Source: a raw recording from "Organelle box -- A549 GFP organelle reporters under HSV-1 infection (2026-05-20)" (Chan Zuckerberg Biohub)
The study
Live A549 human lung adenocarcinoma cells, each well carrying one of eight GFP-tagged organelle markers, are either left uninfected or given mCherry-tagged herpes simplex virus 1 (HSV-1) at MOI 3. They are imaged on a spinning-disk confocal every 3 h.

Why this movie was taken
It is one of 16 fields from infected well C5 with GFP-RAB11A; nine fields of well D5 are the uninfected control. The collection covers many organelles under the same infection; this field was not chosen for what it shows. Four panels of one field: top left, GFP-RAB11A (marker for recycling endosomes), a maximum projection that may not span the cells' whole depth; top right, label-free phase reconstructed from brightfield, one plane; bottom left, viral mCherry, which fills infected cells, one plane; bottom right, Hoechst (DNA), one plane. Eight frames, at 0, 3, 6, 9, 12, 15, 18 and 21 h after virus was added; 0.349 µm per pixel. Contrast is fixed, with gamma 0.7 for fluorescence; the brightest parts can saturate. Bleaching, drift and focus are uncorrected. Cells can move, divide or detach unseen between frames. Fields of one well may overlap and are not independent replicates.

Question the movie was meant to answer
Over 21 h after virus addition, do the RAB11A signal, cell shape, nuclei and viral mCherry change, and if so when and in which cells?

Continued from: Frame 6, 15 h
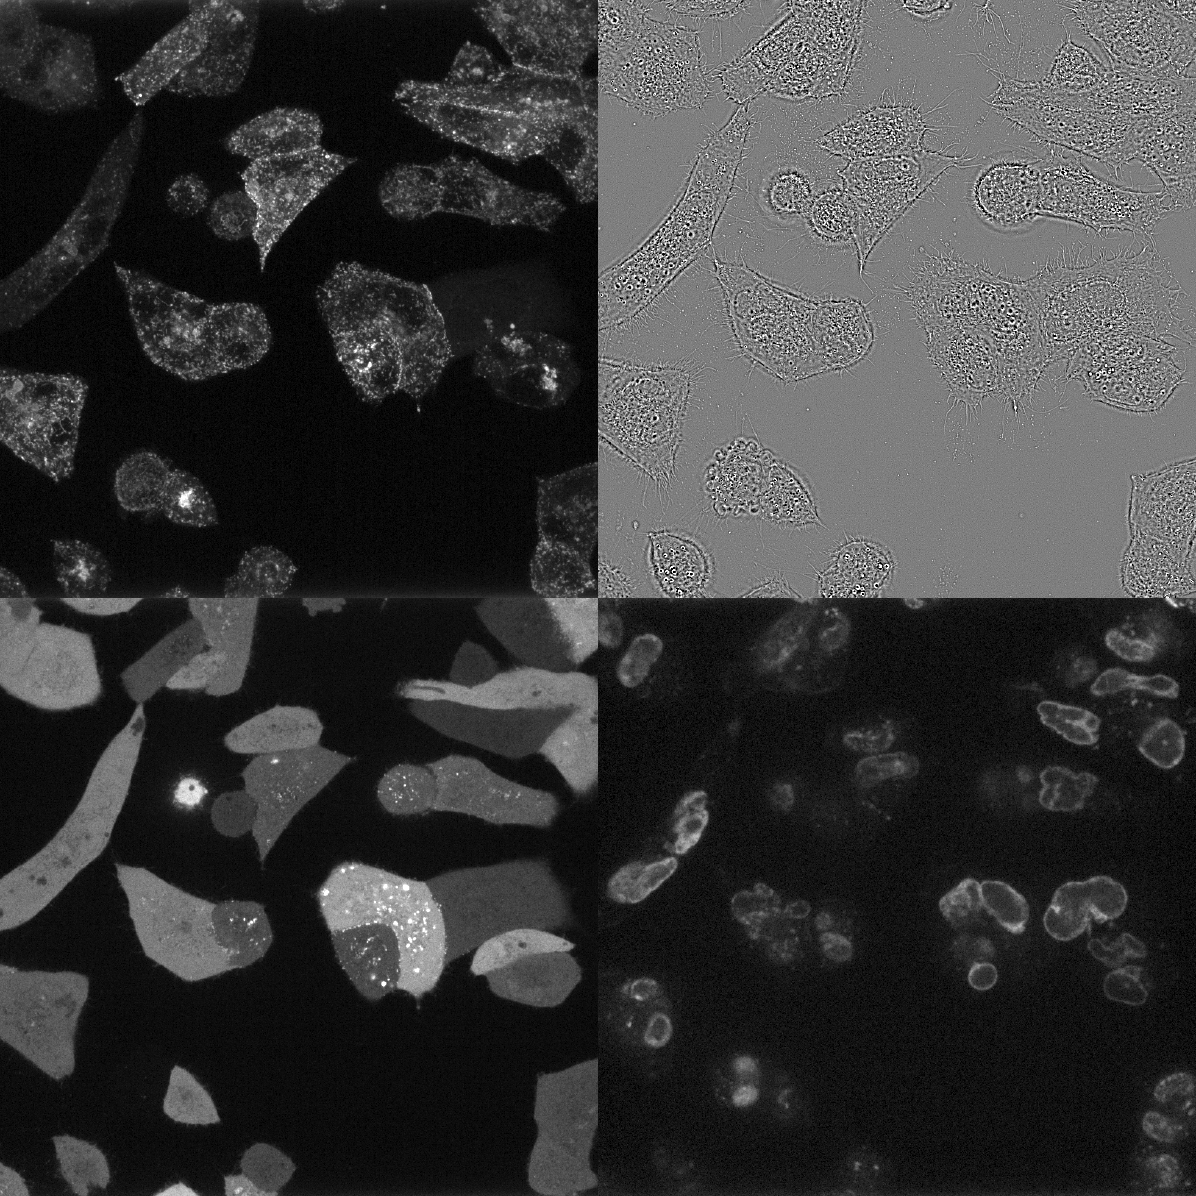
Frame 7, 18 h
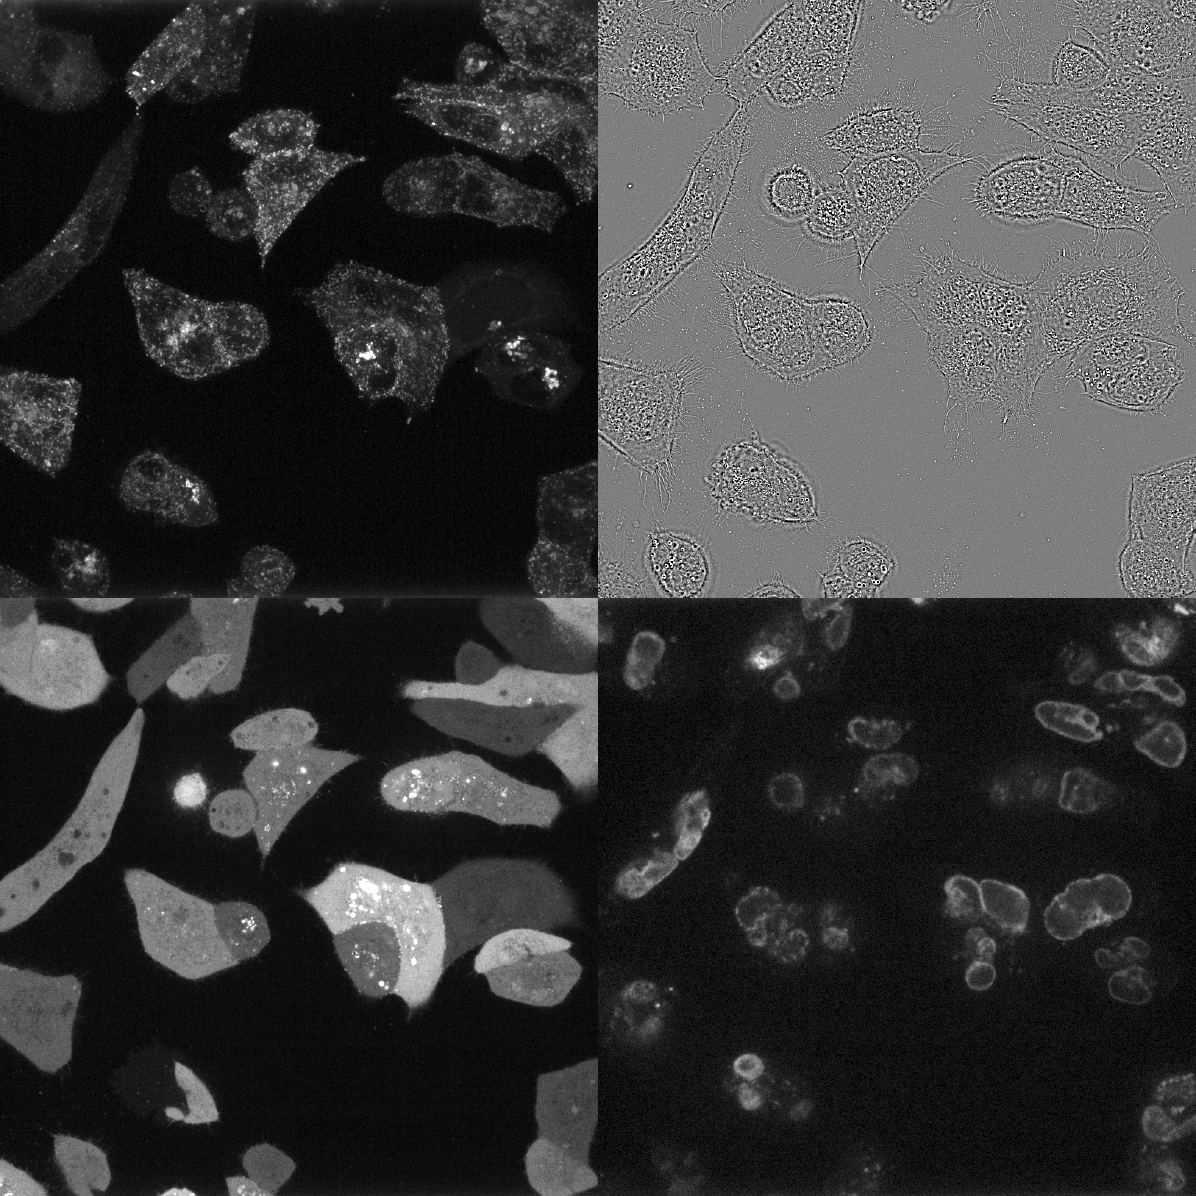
Viral expression now reaches the holdout: the blebbing cell clearly carries faint mCherry, and one lobe of its compact nucleus shows a Hoechst rim around a darker centre while the other stays filled. Its large blebs shrink, though small ones still fringe it, as it flattens against the tapered neighbour, so my 12 h suggestion of a dying cell without expression looks wrong; late infection fits better.

In the central cell, mCherry puncta give way to fewer, larger bodies, probably by clustering or fusion. The two largest, about 33 and 20 µm² in section, lie within the outline of one nucleus, consistent with a viral product aggregating there. The rounded cell of the right-hand pair re-spreads, and its reporter rises toward its partner's. A partial border remains, so cell fusion is unproven; most other neighbours keep sharply different levels, arguing against widespread cytoplasmic mixing.

RAB11A endosomes compact further beside the nested cell's nucleus and into one clump in each of the two overlapping cells at lower right, whose remaining cytoplasm has lost most of its scattered puncta. The marker is also dimmer in most of the field. The tapered cell's cluster loosens, so clustering can reverse. Reporter-excluding vacuoles enlarge in the spindle cell and multiply in the sphere touching the triangular cell, possibly swollen endosomes or lysosomes.

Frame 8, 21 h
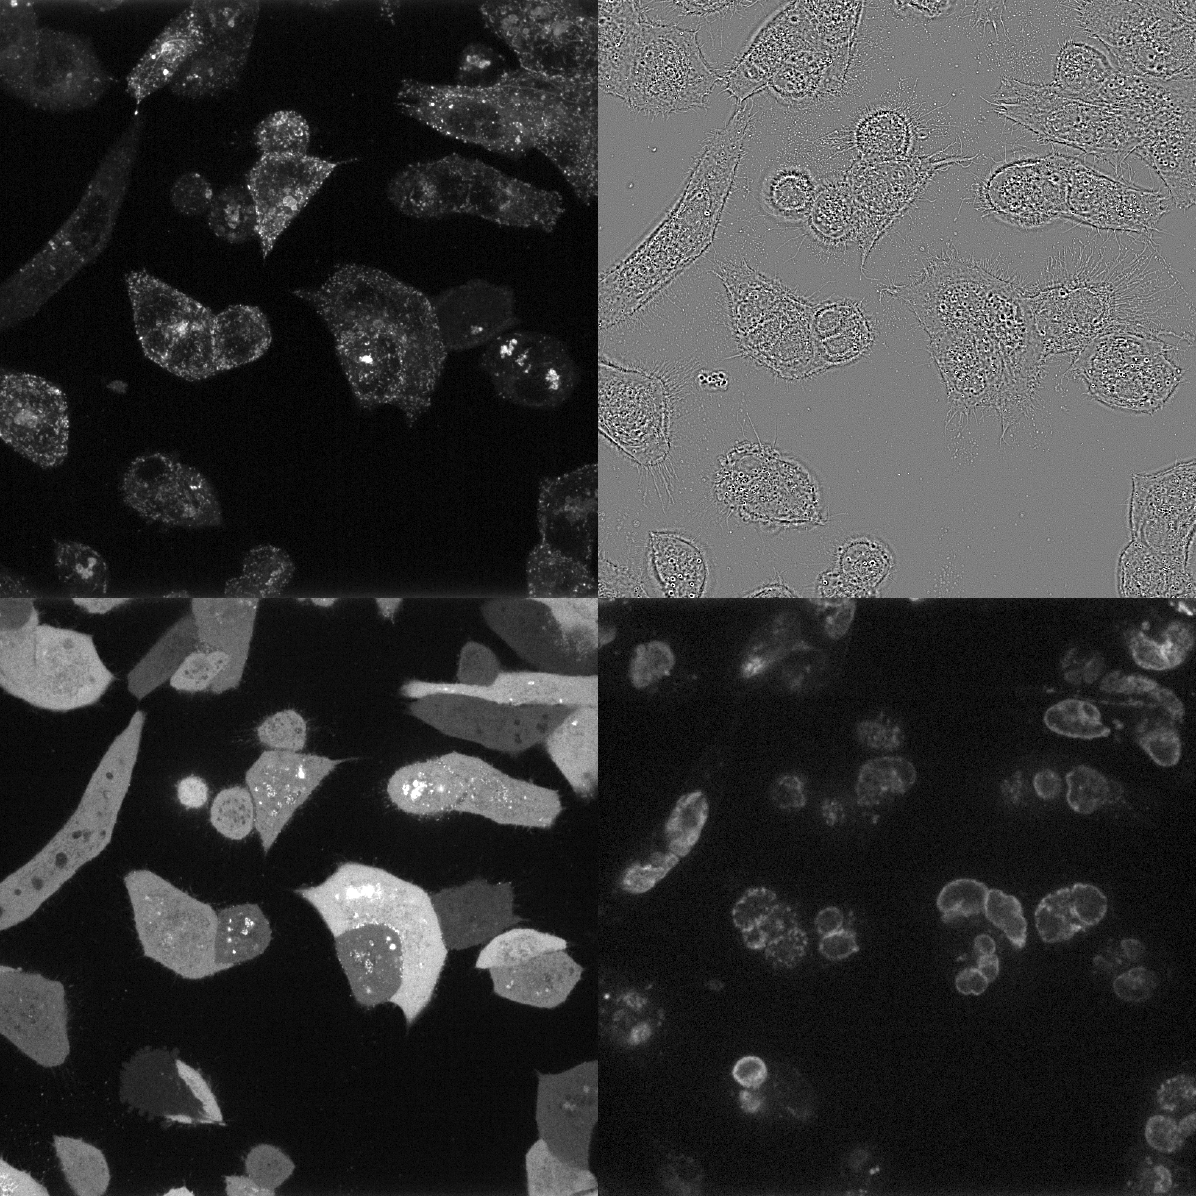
Late infection brings another wave of contraction, while most cells stay attached and keep their diffuse mCherry. The flat RAB11A-poor cell pulls in to about half its area (roughly 1,130 to 540 µm²), leaving a fan of retraction fibres, and the oval cell above the triangular one rounds into a sphere; probably adhesions weaken under actomyosin tension. The RAB11A-poor cell remains low in mCherry, so contraction still does not scale with reporter level.

The central cell gathers its largest mCherry bodies into one dense mass, about 43 µm² in section, lying over the chromatin-poor interior of one nucleus. That fits a viral product condensing in the nucleus better than vesicles transported beside it, although a body above or below the nucleus is not excluded. The triangular cell also gains puncta, over its nucleus and among RAB11A-bright vesicles. The brightest small sphere dims, perhaps leaking or degrading the protein, as its neighbouring sphere brightens. The formerly blebbing cell brightens and its nuclear Hoechst rim sharpens, supporting late infection.

RAB11A clumps persist in the two overlapping lower-right cells but shrink in the nested cell and nearly vanish in the tapered one, and the marker's level within cells is now about a third below its 12 h value. Uninfected cells at this time form a closed sheet with filled nuclei, steady RAB11A and no such compact clumps, so clustering and dimming probably belong to infection, though clustering is heterogeneous and partly reversible.

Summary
RAB11A recycling endosomes return internalised membrane to the surface; HSV-1 meanwhile uses the nucleus to express and copy its genome. At 0 h these A549 cells formed a cohesive sheet with scattered RAB11A puncta and no detectable viral mCherry. By 3 h they had begun to pull apart, before any reporter appeared, and most area was lost by 9 h (74% of the field covered at 0 h, 55% at 6 h, 45% at 9 h). mCherry was first seen at 6 h in a few cells, spread by 9 h and reached nearly all by 12 h, with large differences between neighbours; two late cells followed at 15 and 18 h. Hoechst-stained chromatin moved to the nuclear rim, suggested at 6 h and widespread by 12 h, probably displaced by viral replication compartments, as in other work (PMC6832731). From 9 h one cell carried mCherry puncta, many of them over its nuclei; by 15 h several cells did, and by 21 h the central cell's largest had merged into a mass over one nucleus. RAB11A gathered into bright clusters in some cells from 12–15 h, which later persisted, shrank or dispersed, while its level elsewhere fell by about a third from 12 to 21 h. Some cells rounded while others re-spread, and most stayed attached to 21 h.

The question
The movie, with its controls, largely answers. mCherry rises from 6 h and is widespread by 12 h, and Hoechst margination accompanies it (6, 9 and 12 h). The blebbing cell supports the link: filled nucleus and at most a trace of mCherry through 15 h, then clear reporter and a Hoechst rim at 18–21 h. Shape changes start at 3 h, before detectable mCherry, and do not scale with its level. Two uninfected fields close their gaps, keep filled nuclei, show no mCherry and hold their RAB11A level from 12 to 21 h; they have occasional bright perinuclear spots but not the late compact clumps, whereas a second infected field repeats the separation, margination, dimming and clumps. Contraction, RAB11A dimming and clustering therefore probably belong to infection, although clustering affects only some cells and can reverse, and only one control and one infected well were compared. Three-hour gaps, single planes and projection limit tracking and intensity comparisons.

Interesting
1. mCherry concentrates in bodies that enlarge and merge (9–21 h), and in the central cell most of their area lies within nuclear outlines. Nuclear aggregates form in other work when the HSV-1 capsid protein VP26 carries a poorly tolerated fluorescent tag (PMC3432071), but this record does not say which protein is tagged. The gathering is clear, the identity a guess. Z-stacks with a nuclear-envelope marker, capsid staining and correlative electron microscopy would test it; LysoTracker would test the cytoplasmic bodies.

2. The blebbing cell clearly expresses mCherry only at 18 h, while touching an already positive neighbour, and a small sphere does so at 15 h in the same situation. These could be slow primary infection or second-round spread; I cannot favour either. Adding neutralising antibody after entry, with faster imaging, would test extracellular spread, but direct cell-to-cell transfer may resist antibody, so a glycoprotein E-deficient virus should be compared.

3. Vacuoles excluding mCherry enlarge in the spindle cell and appear in rounded cells (15–21 h), perhaps swollen endosomes or lysosomes. The exclusion is clear, the origin a guess. They show no obvious bright RAB11A rim, which argues weakly against recycling endosomes. Fluid-phase dextran, LAMP1 and PIKfyve activity measurements, in infected and uninfected cells, would identify them.

